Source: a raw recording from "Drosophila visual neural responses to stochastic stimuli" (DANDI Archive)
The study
The authors image neurons of the motion-detection circuit in the optic lobe of living fruit flies by two-photon microscopy. Direction-selective T4 (light edges) and T5 (dark edges) cells compare signals from neighbouring points in space; Mi4 is an inhibitory input to T4. Ion channel expression is altered in single cell types to ask how input timing bears on speed tuning.

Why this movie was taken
It is one of many recordings, not chosen for what it shows. By its label (T4T5_GC6f_Mi4) this female is a genetic control: Mi4 driver, no manipulation. T4 and T5 express GCaMP6f, brighter when calcium rises. Left: fluorescence, fixed contrast. Right: dF/F against each pixel's 25th percentile in this clip, -32.8% (black) to +348.1% (white). The clip covers 0 to 59.69 s, the first 780 of 12762 raw frames, 4 averaged per frame (about 0.31 s), assuming 13 Hz; a header says 3 Hz, taken as an error. Visual stimuli were used in the session, but what was shown and when is not stored. Stripes or uniform flicker are probably stray stimulus light. Stored frames appear motion-corrected, which can leave black margins and jumps; bleaching is uncorrected. Slight smoothing; scale and orientation unknown.

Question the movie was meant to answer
Does T4 and T5 calcium change during this minute in a control fly, and if so where and when?

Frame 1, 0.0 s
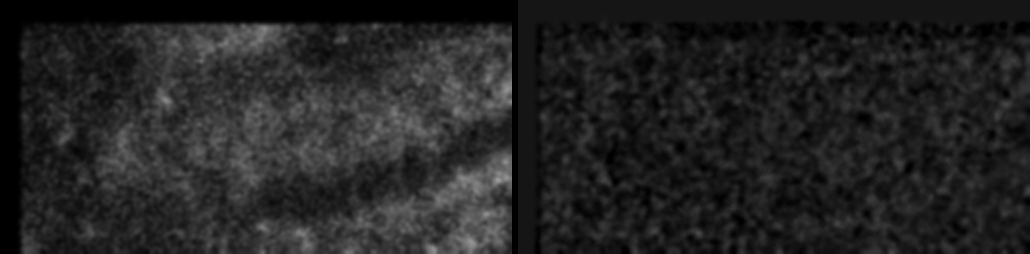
T4 and T5 are the first strongly direction-selective neurons in the fly's motion pathway. From other work, T4 dendrites in the medulla compare signals from neighbouring points in space to detect moving light edges, while T5 dendrites in the lobula do the same for dark edges. Both send axons to the lobula plate, where terminals sort into four layers by preferred direction. Mi4 shapes T4's response by delivering delayed inhibition from one side of its receptive field, so when a moving edge reaches each input decides whether excitation escapes suppression. The wider study alters channels in single cell types to test how that timing sets speed tuning; this control fly, carrying the Mi4 driver alone, should show the unaltered circuit.

Depolarization opens calcium channels, and GCaMP6f reports the calcium that enters. Here the T4 and T5 processes form broad, grainy bands of neuropil separated by a darker, label-poor strip, probably either a boundary between neuropils or a gap between layers; the frame cannot tell which, or separate T4 from T5. The cells appear to be near resting calcium: dF/F is low and finely speckled throughout, as photon noise would be, with no terminal or cluster standing out. The visible bands therefore mainly reflect where the indicator is expressed and its baseline brightness.

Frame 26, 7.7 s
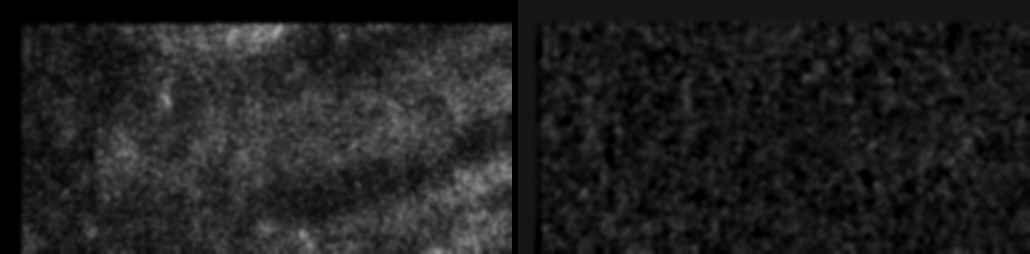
T4 and T5 stay quiet over these eight seconds. No terminal, patch or layer of the neuropil rises and holds above the speckle, and the dF/F grain rearranges from moment to moment without settling along the bands, as photon noise would. A few compact bright spots, including those beside the dark strip, flicker in raw fluorescence, but no matching dF/F rise persists, so noise or slight movement through the focal plane is a likelier cause than sustained calcium entry.

In other work, T4 and T5 respond to local light or dark pulses as well as to motion, with an extra boost when neighbouring inputs arrive in the preferred sequence (PMC5582866). A scene that does not change gives them little to signal. This silence would therefore fit a blank or stationary display, or changes outside these cells' receptive fields, but the stimulus is unknown. The weak background over the whole field only drifts slightly downward, with no step to suggest a change of display. Because dF/F is measured against the clip's own baseline, a steady level of activity would also be hidden.

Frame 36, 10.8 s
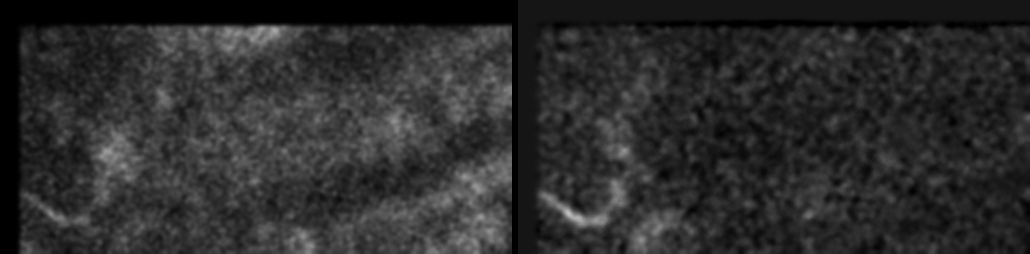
T4 and T5 cells have begun to respond, in brief local calcium rises. From about 8.6 s, a small patch at the end of the dark strip brightens. By 9.2 s a broader patch in the middle of the main band joins it; this peaks at 9.5 s and is fading by 9.8 s. At 10.2 s activity is weak and lies slightly farther along the band. A thin, curved neurite at the opposite end then lights from 10.5 s, and by 10.8 s it and the patches along its course show the strongest dF/F so far.

Alongside these confined responses, a uniform glow rises from about 9 s. It adds the same amount of light to labelled and label-poor tissue, so it is probably stray light from a brightening display rather than calcium. The bout may therefore be driven by light edges, which would favour T4, although the stimulus itself is not recorded.

The thin fibre is probably a T4 or T5 neurite, or a small bundle. Because the optic lobe maps visual space, the local, staggered responses could mean edges crossing different receptive fields. The bands hold their positions, favouring calcium entry over tissue shift.

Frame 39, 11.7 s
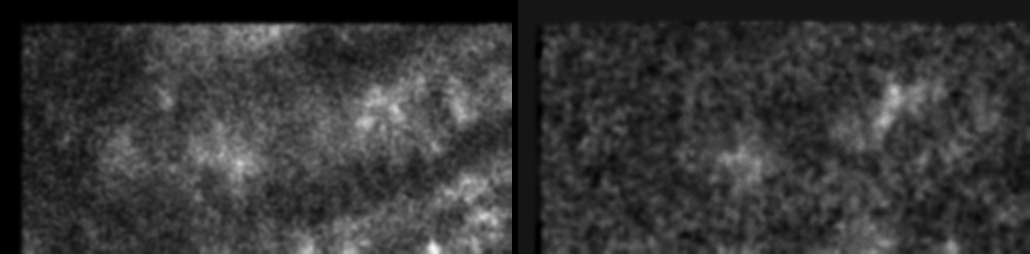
The T4 and T5 response is moving on: the first neurites fall silent while cells farther along the same band take over. At 11.1 s the curved neurite is still active, a short segment lights beside it, and a new patch appears deeper in the band. By 11.4 s the neurite has lost about half its signal or more while that patch persists, and by 11.7 s, with the neurite silent, the activity lies a step farther inward. A second, separate site near the band's opposite end appears faintly at 11.4 s and becomes the strongest by 11.7 s.

The neurite's fall over about 0.6 s suggests that its drive ended and calcium cleared quickly, perhaps helped by a thin process's large surface for its volume. The stepwise inward shift would fit an edge crossing neighbouring receptive fields. Two simultaneous sites could mean two edges, or T4 and T5 groups answering different features. A focal shift alone would not easily produce this ordered handover. The uniform glow is still climbing, so the display is probably still brightening.

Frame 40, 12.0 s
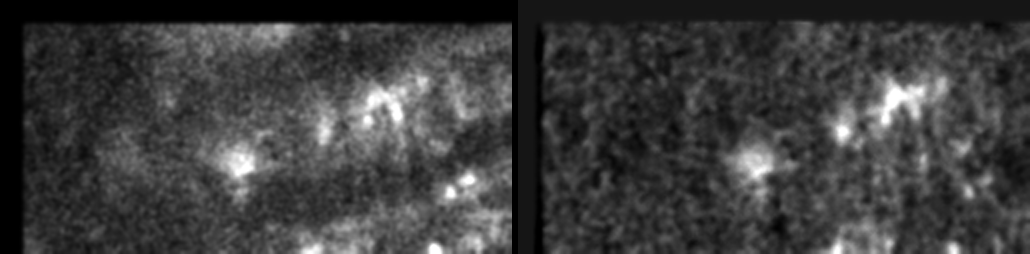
T4 and T5 are now active at several sites at once, and for this step the response grows in place. The site near the band's far end, already the strongest at 11.7 s, roughly doubles and becomes a branched structure as both limbs rise together. A compact neighbour, weak before, more than triples beside it, and the inward patch doubles without taking another step. Across the dark strip, a patch and several spots in the other band also roughly triple.

The branched form probably belongs to the terminal or dendritic arbor of one or a few cells, filling with calcium while synaptic drive continues. GCaMP6f responds quickly enough that a rise across successive frames suggests sustained or newly recruited input. Co-activity in both bands could mean different T4/T5 groups, or two compartments of the same cells. The spots beside the strip rise in step with the arbor, so calcium entry explains them better than a change of focus. A single edge could still account for the spread if each response outlasts the edge's passage, but a wider or multi-edge stimulus is also possible.

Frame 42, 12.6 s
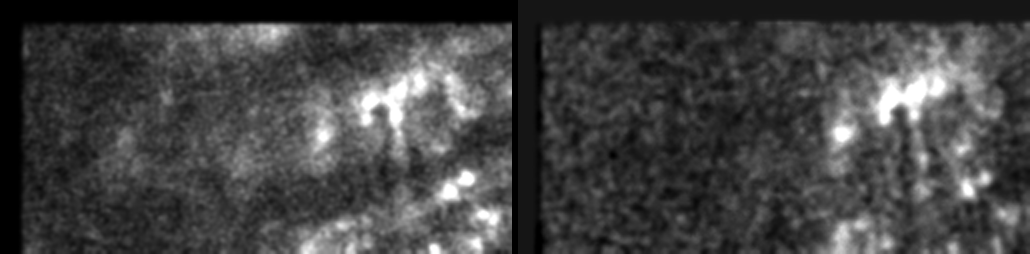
T4 and T5 activity is now concentrating at one end of the band: the inward patch shuts off while the branched arbor strengthens and recruits its surroundings. The patch drops to about 60% of its peak by 12.3 s and a quarter by 12.6 s, so its drive has probably ended. Over the same 0.6 s both arbor limbs reach the dF/F display ceiling, then a neighbour farther outward joins them and a fainter curved process beyond it begins to rise. The compact site on the inner side stays active, so this is an expansion rather than a clean handover.

Thin, beaded neurites also light up by 12.3 s, running from the arbor toward the other band. They are probably axons or neurite bundles linking dendrites to terminals, which favours a gap crossed by fibres over a mere layer boundary and makes shared cells more plausible. In other work, T5 fibres between lobula and lobula plate run in sheets of this kind (PMC6797552), though these neuropils are not identified here. The spots beside the strip now show strong dF/F. The uniform glow has levelled off, so the display has probably finished brightening.

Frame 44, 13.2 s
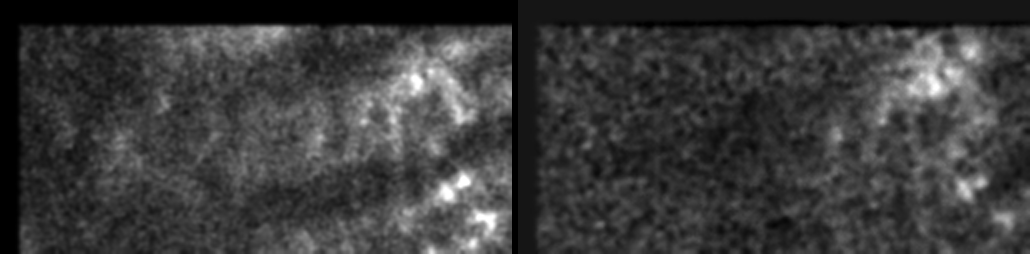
The T4 and T5 response is ending, and it shuts off from the inner side outward. The compact inner site weakens by 12.9 s and holds only about a third of its peak at 13.2 s. The branched arbor follows, its limbs and the beaded neurites fading together, while its outer neighbour barely declines, so the activity's centre shifts to the outer side. Weaker patches farther outward rise as the arbor falls, so the expansion I described looks more like the leading half of an outward handover.

Drive has probably left the inner cells, and the decay over about 0.6 s reflects calcium clearance plus GCaMP6f's own off-rate. An edge passing across neighbouring receptive fields would fit. Delayed inhibition, including from Mi4 onto T4, could sharpen the end, but cannot be seen here. Across the strip, one patch halves by 12.9 s and halves again by 13.2 s, while the spots beside it keep most of their signal, so the bands do not switch off as one.

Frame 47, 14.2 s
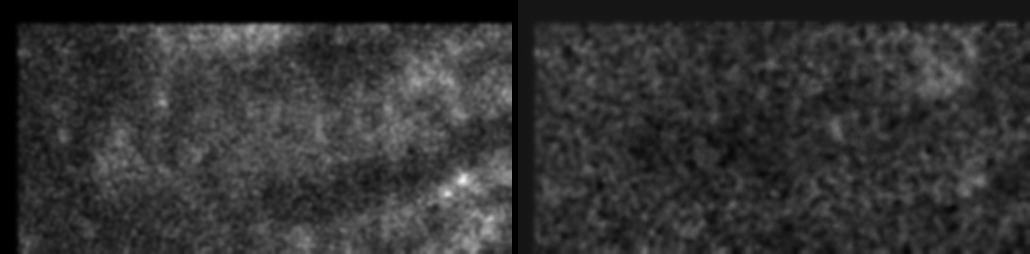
T4 and T5 are returning to rest in both bands, and no new group takes over. The outer site dims in place from 13.2 s, its patches losing strength together until about half its signal remains, as a faint, diffuse rise, at 14.2 s. Across the strip, the paired spots still hold clear dF/F at 13.5 s and lose about half of it by 14.2 s, while a patch farther from the strip fades sooner. The spots' raw light falls in step with their dF/F, so most of it was calcium signal rather than resting indicator.

A decline over about a second, without re-ignition, suggests that excitatory drive has ended and that pumps and buffers are clearing calcium, with GCaMP6f's off-rate slowing the visible fall. The slight dF/F rise that remains across the whole field is equal in label-poor tissue, so it is probably display light, not calcium. The display has therefore probably stayed bright while the cells fall silent, as they would once an edge has passed, rather than signalling brightness itself. The edge may also have moved to receptive fields outside the imaged area.

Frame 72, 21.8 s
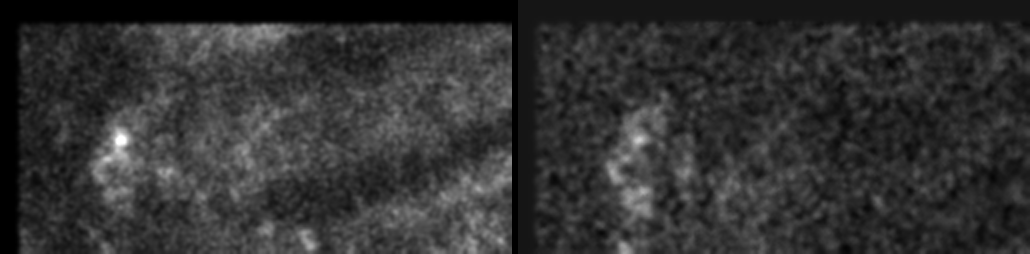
T4 and T5 stay near resting calcium for about five seconds, then a new group responds at the end of the band opposite the branched arbor. The last activity, in the spots beside the dark strip and the outer site, is almost gone by 14.5 s; the curved neurite flickers weakly at 15.1 s, and nothing else holds through 19.4 s. From 19.7 s a small site lights near the edge of the imaged area, and by 20.6 s a faint patch joins it at that end of the band. By 21.8 s a curved chain of patches is active, with weaker ones just inward, while the arbor and the spots beside the strip remain silent.

The uniform glow stays high throughout the silence, so the cells probably rest while the display is bright but unchanging. The chain probably consists of dendrites or terminals of several neighbouring cells, since separate patches rise together. Silence followed by local activation fits a stimulus re-entering this group's receptive fields, perhaps starting a second sweep, though one onset cannot show that. A field-wide light change would not easily explain so confined a rise.

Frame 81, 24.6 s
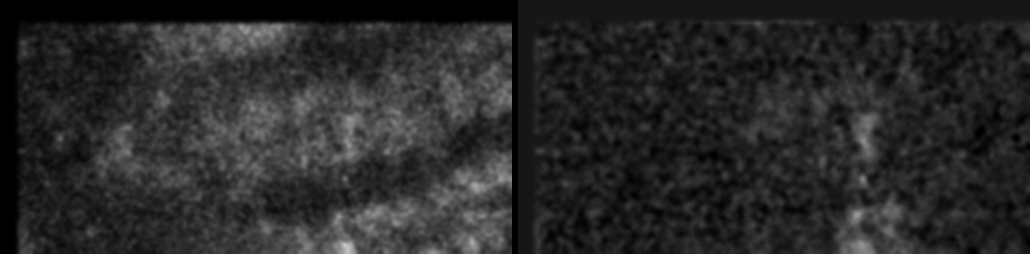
T4 and T5 activity now travels inward along the band from the end where it began, supporting the second sweep I suggested. The curved chain peaks at 22.2 s, with two patches just inward joining it. By 22.8 s those patches and the chain's lower part have gone quiet, leaving only its upper limb. A weak, diffuse patch follows nearby at 23.4 s, then one farther inward at 23.7 s that is already fading at 24.0 s. By 24.6 s activity appears well along the band, while the starting end is silent.

The uniform glow falls over these same seconds, so the display is probably darkening and the sweep driven by dark edges, which would favour T5. It runs the same way as the main sweep of the first bout, from the curved neurite's end toward the branched arbor, so the two may share a direction of motion with opposite contrast.

This last site lies opposite active patches across the dark strip, with tiny spots between them. They could be one retinotopic group seen in two compartments, joined by its neurites, though separate cells sharing a stimulus would look similar. The weak middle steps suggest that many cells along the path respond poorly or lie outside the focal plane.

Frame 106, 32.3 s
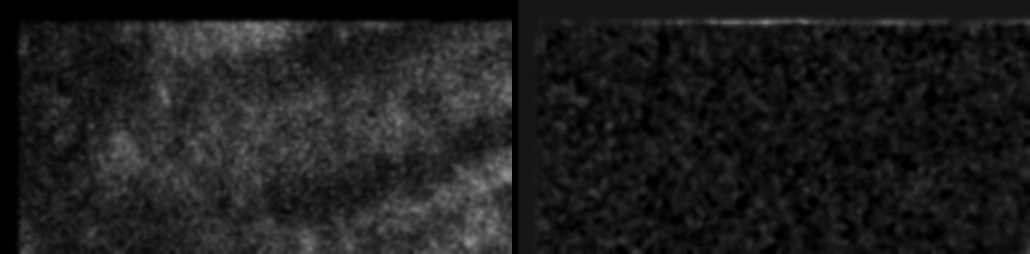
T4 and T5 complete a second bout of activity and return to rest, but the last responses no longer continue in the sweep's direction. The site well along the band is strongest at 24.9 to 25.2 s, just after its partners across the strip. By 25.8 s both have nearly gone and a patch back toward the starting end has begun to rise. It peaks at 27.4 s, with a thin trace running toward a small site across the strip, while a hooked process at the starting end lights again from 26.8 s. Only traces remain at 28.3 s, and nothing sustained appears through 32.3 s.

The return means the single inward sweep I proposed cannot be the whole bout; a second edge, reversed motion or cells tuned to another direction could each re-excite this region. The glow reaches its floor by about 28 s, just as activity ends, and the cells then rest in what is probably darkness. Responses thus coincide with change in light of either sign, not with its level. Spots across the inner end of the strip brighten modestly in dF/F at 25.8 to 27.4 s, by calcium entry or focal drift.

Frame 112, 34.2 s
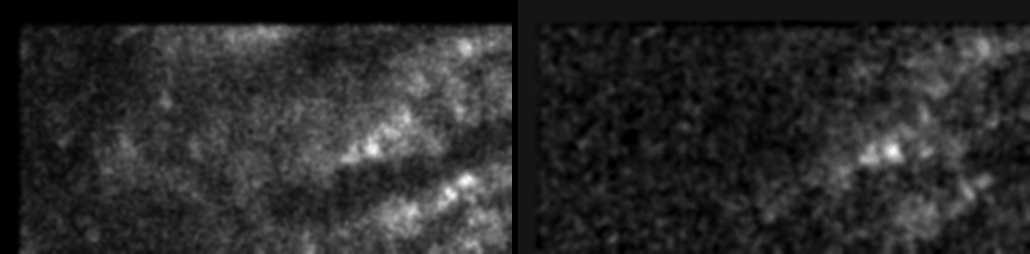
T4 and T5 begin a third bout after several seconds of rest, and activity passes from the middle of the main band to groups flanking the dark strip. By 32.9 s, weak patches rise in the mid-band with a compact site at the strip's inner end. They strengthen and merge through 33.5 s, then fade by 33.8 s as both bands start responding farther along the strip. At 34.2 s a chain of spots bordering the strip jumps to strong dF/F, with broader rises farther out and across the strip.

The uniform glow starts to climb again with this bout, as it did with the first, and the same mid-band cells and strip-end site open both, about 24 s apart. Brightening probably drives this group each time, so T4 is favoured. Onsets near 8.6, 20.6 and 32.9 s now fit a stimulus that alternates between brightening and darkening about every 12 s. The near-simultaneous rise in both bands fits shared cells or shared drive. The imaged tissue shifts only very slightly near 33.8 s, too little to explain these strong, confined responses.

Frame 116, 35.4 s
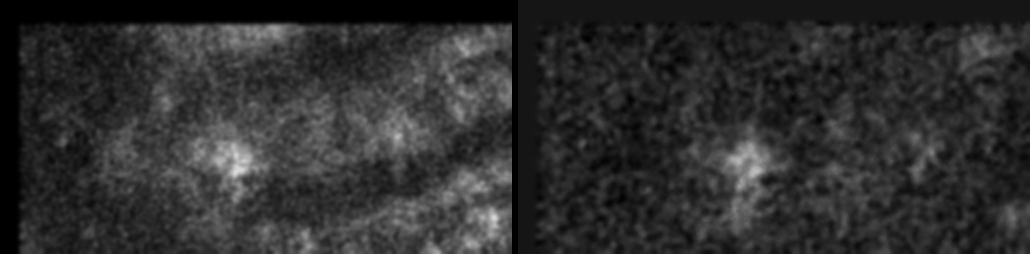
T4 and T5 activity now runs along the main band, away from the groups beside the dark strip, in a stepwise handover. The bordering spots peak at 34.5 s as an elongated site farther inward switches on. That site is strongest at 34.8 s and fading by 35.1 s, when a new patch appears a step beyond it. By 35.4 s this patch dominates, with a faint process extending from it, while the earlier sites are nearly silent.

Each group's brief response and the one-way order fit an edge crossing neighbouring receptive fields. This reverses the spread seen at the start of the bout, so a second edge or changed direction is plausible, though the stimulus remains unknown. A faint curved strand between the last two sites at 35.1 s is probably a neurite or weakly driven neighbours.

The outer band fades more gradually, without joining this sequence. Across the strip, dF/F falls to weak patches although raw brightness persists, so much of that light is probably baseline indicator.

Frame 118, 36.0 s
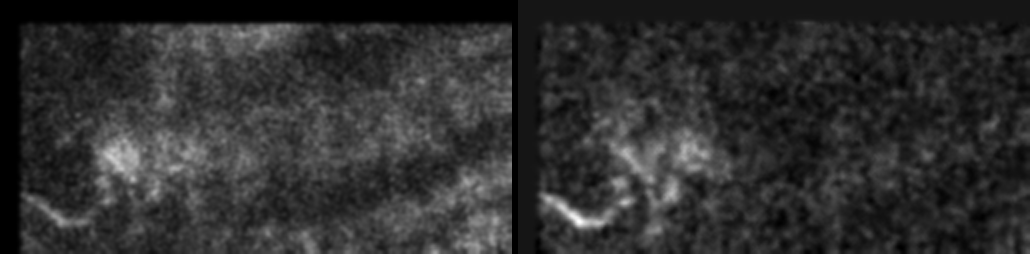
T4 and T5 activity completes its run along the main band, reaching the end farthest from the groups beside the dark strip. By 35.7 s the patch that dominated at 35.4 s has largely handed over to a diffuse neighbour a step beyond, with small spots below it. By 36.0 s activity has spread into several patches and short oblique processes farther on, while a thin, curved neurite, barely above background 0.3 s earlier, shows the strongest dF/F.

This is probably the neurite that lit at 10.8 s, but the order is reversed. In the first bout, after the same mid-band opening, activity started at this neurite and stepped along the band toward the arbor near the far end; now it comes from that end and arrives here last. Each group's brief response would fit an edge crossing the same receptive fields in the opposite direction, under similar brightening. The neurite's steep rise probably reflects depolarization reaching a thin process, whose small volume lets modest calcium entry raise concentration quickly. The bands hold their positions, so focal shift is unlikely to be the main cause. The groups beside the strip are near baseline.

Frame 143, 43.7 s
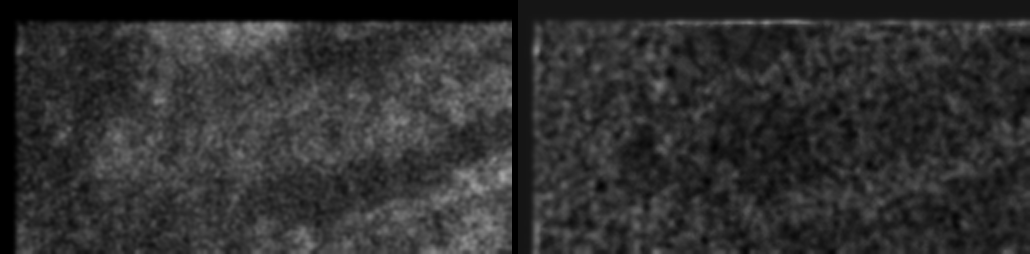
T4 and T5 finish the third bout at the end of the main band and return to rest. By 37.2 s the scattered patches have fallen silent, while an elongated process beside the curved neurite holds strong dF/F and nearly joins it. The two are probably parts of one cell or bundle, although neighbours sharing a stimulus would look similar. The neurite stays above half its peak for about 1.5 s and then decays over another second, longer than in the first bout, where it was strong for about 0.6 s. Drive here probably lasts longer or repeats.

From 37.2 s a small branched process at the band's opposite end also lights, near the arbor of the first bout. It is strongest, though far weaker than in that bout, at 37.8 to 38.2 s. It has its own rise and fall while the neurite fades, so a second group of cells probably has its own drive.

Both ends are near baseline by 39.1 s, and nothing sustained appears to 43.7 s. The uniform glow has climbed to its plateau by 37.8 s and stays there, so the cells again rest while the display is probably bright and steady.

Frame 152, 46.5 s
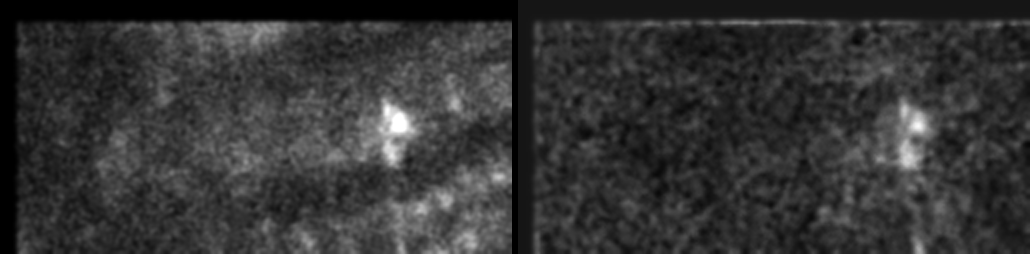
T4 and T5 stay near resting calcium for most of this interval, then begin a fourth bout abruptly at a site in the main band beside the dark strip. A faint, diffuse rise may precede it at 46.2 s, and by 46.5 s a two-lobed structure shows strong dF/F with a weaker halo. A small streak lights across the strip, roughly in line with it. The lobes are probably parts of one or a few arbors, depolarized steeply enough to fill with calcium within about 0.3 s. The halo could be weakly driven neighbours or out-of-focus light.

The partner across the strip again fits shared cells or shared drive. This bout opens while the display is probably still bright, as the second did about 26 s earlier, but at the opposite end of the band. That would suit a dark edge entering from the other side, though one onset cannot show it. Spots across the strip's inner end brighten at 45.5 to 45.8 s with a moderate dF/F rise, so they could be the bout's first responders; focal drift also remains possible.

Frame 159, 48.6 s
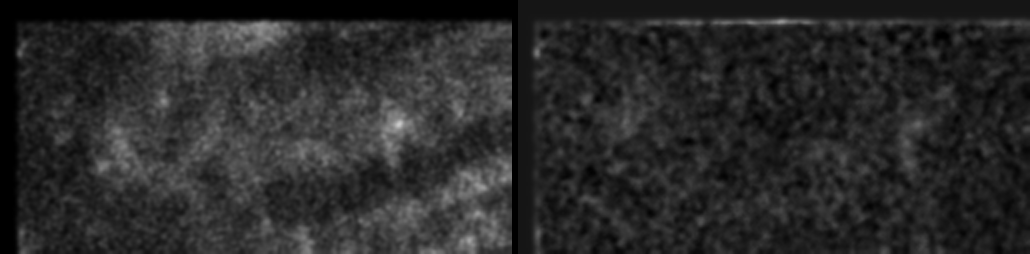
T4 and T5 complete a short fourth bout that sweeps inward along the main band, almost to its far end, and dies away within about two seconds. By 46.8 s the two-lobed arbor reaches the dF/F display ceiling and compact neighbours switch on beside it. They are strongest at 47.1 s. A compact pair of sites well along the band then peaks at 47.7 s, patches a step beyond at 48.0 s, and a faint, diffuse rise reaches the far end by 48.3 s. Only traces remain at 48.6 s.

This ordered run would fit an edge crossing successive receptive fields. The glow falls steeply as it proceeds, so the display is probably darkening, as in the second bout, but the run goes the opposite way, from the arbor end toward the curved neurite. Dark-edge motion in the reverse direction, favouring T5, is therefore plausible.

A thin process runs from the arbor's base across the dark strip to the streak beyond it, and the main neighbour sends a similar, fainter one toward the strip. These are probably neurites of the active cells, so shared cells now explain the paired activity better than shared drive alone. The arbor's elongated limb outlasts the others, suggesting longer drive there or simply a larger calcium load to clear.

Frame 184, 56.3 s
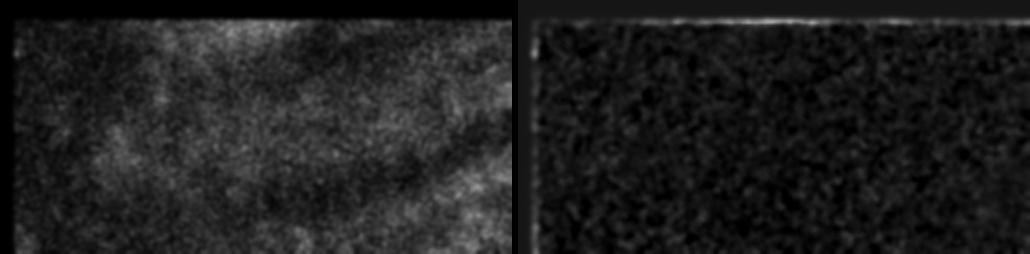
T4 and T5 clear the last of the fourth bout and then rest. The elongated limb of the arbor beside the dark strip still held a trace of dF/F at 48.6 s. By 49.8 s that trace and its raw bright spot have both gone, so the light there was mostly calcium signal rather than resting indicator. The weak rise across the whole field also drops away by about 50 s. Bright and dim tissue lose the same amount of light, so this is probably the display finishing its darkening rather than calcium clearing from many weakly driven cells.

One small response follows, at a compact process near the band's far end, away from the strip. It rises from 50.8 s, peaks at 51.4 s with about a doubling of local fluorescence, and is nearly gone by 52.0 s. Its hooked shape matches the process that responded twice in the second bout, so brief calcium entry in the same cells is likelier than focal drift. They may respond late to the darkening, as they did before.

Nothing else rises through 56.3 s, nearly 10 s after the last onset, and the glow stays low: the cells again rest while the display is probably dark and steady.

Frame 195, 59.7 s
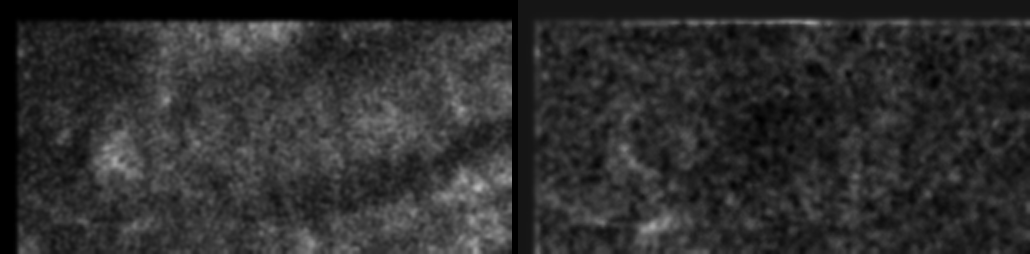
T4 and T5 open a fifth bout in the middle of the main band, and this opening fades within about two seconds. The cells are at rest at 56.9 s. A faint mid-band rise starts at 57.2 s, and by 57.5 s a broad group and a compact site at the dark strip's inner end are active together. The group is strongest at 57.8 to 58.2 s; by 58.5 s the compact site is nearly silent and the weaker group persists, slightly nearer the strip side. At 59.1 s only traces remain.

The glow begins to climb with this bout, and the opening matches those of the first and third, each about 24 s after the last, so brightening probably drove the same receptive fields again. No strong response follows beside the strip, as it did in the third bout. Instead the curved neurite and a short segment near it rise weakly at 59.4 to 59.7 s, about two seconds after the opening, as in the first bout. This may be the start of that bout's sweep, but the clip ends here.

The minute shows local calcium responses at each change of light in this control, but cannot isolate Mi4's contribution.

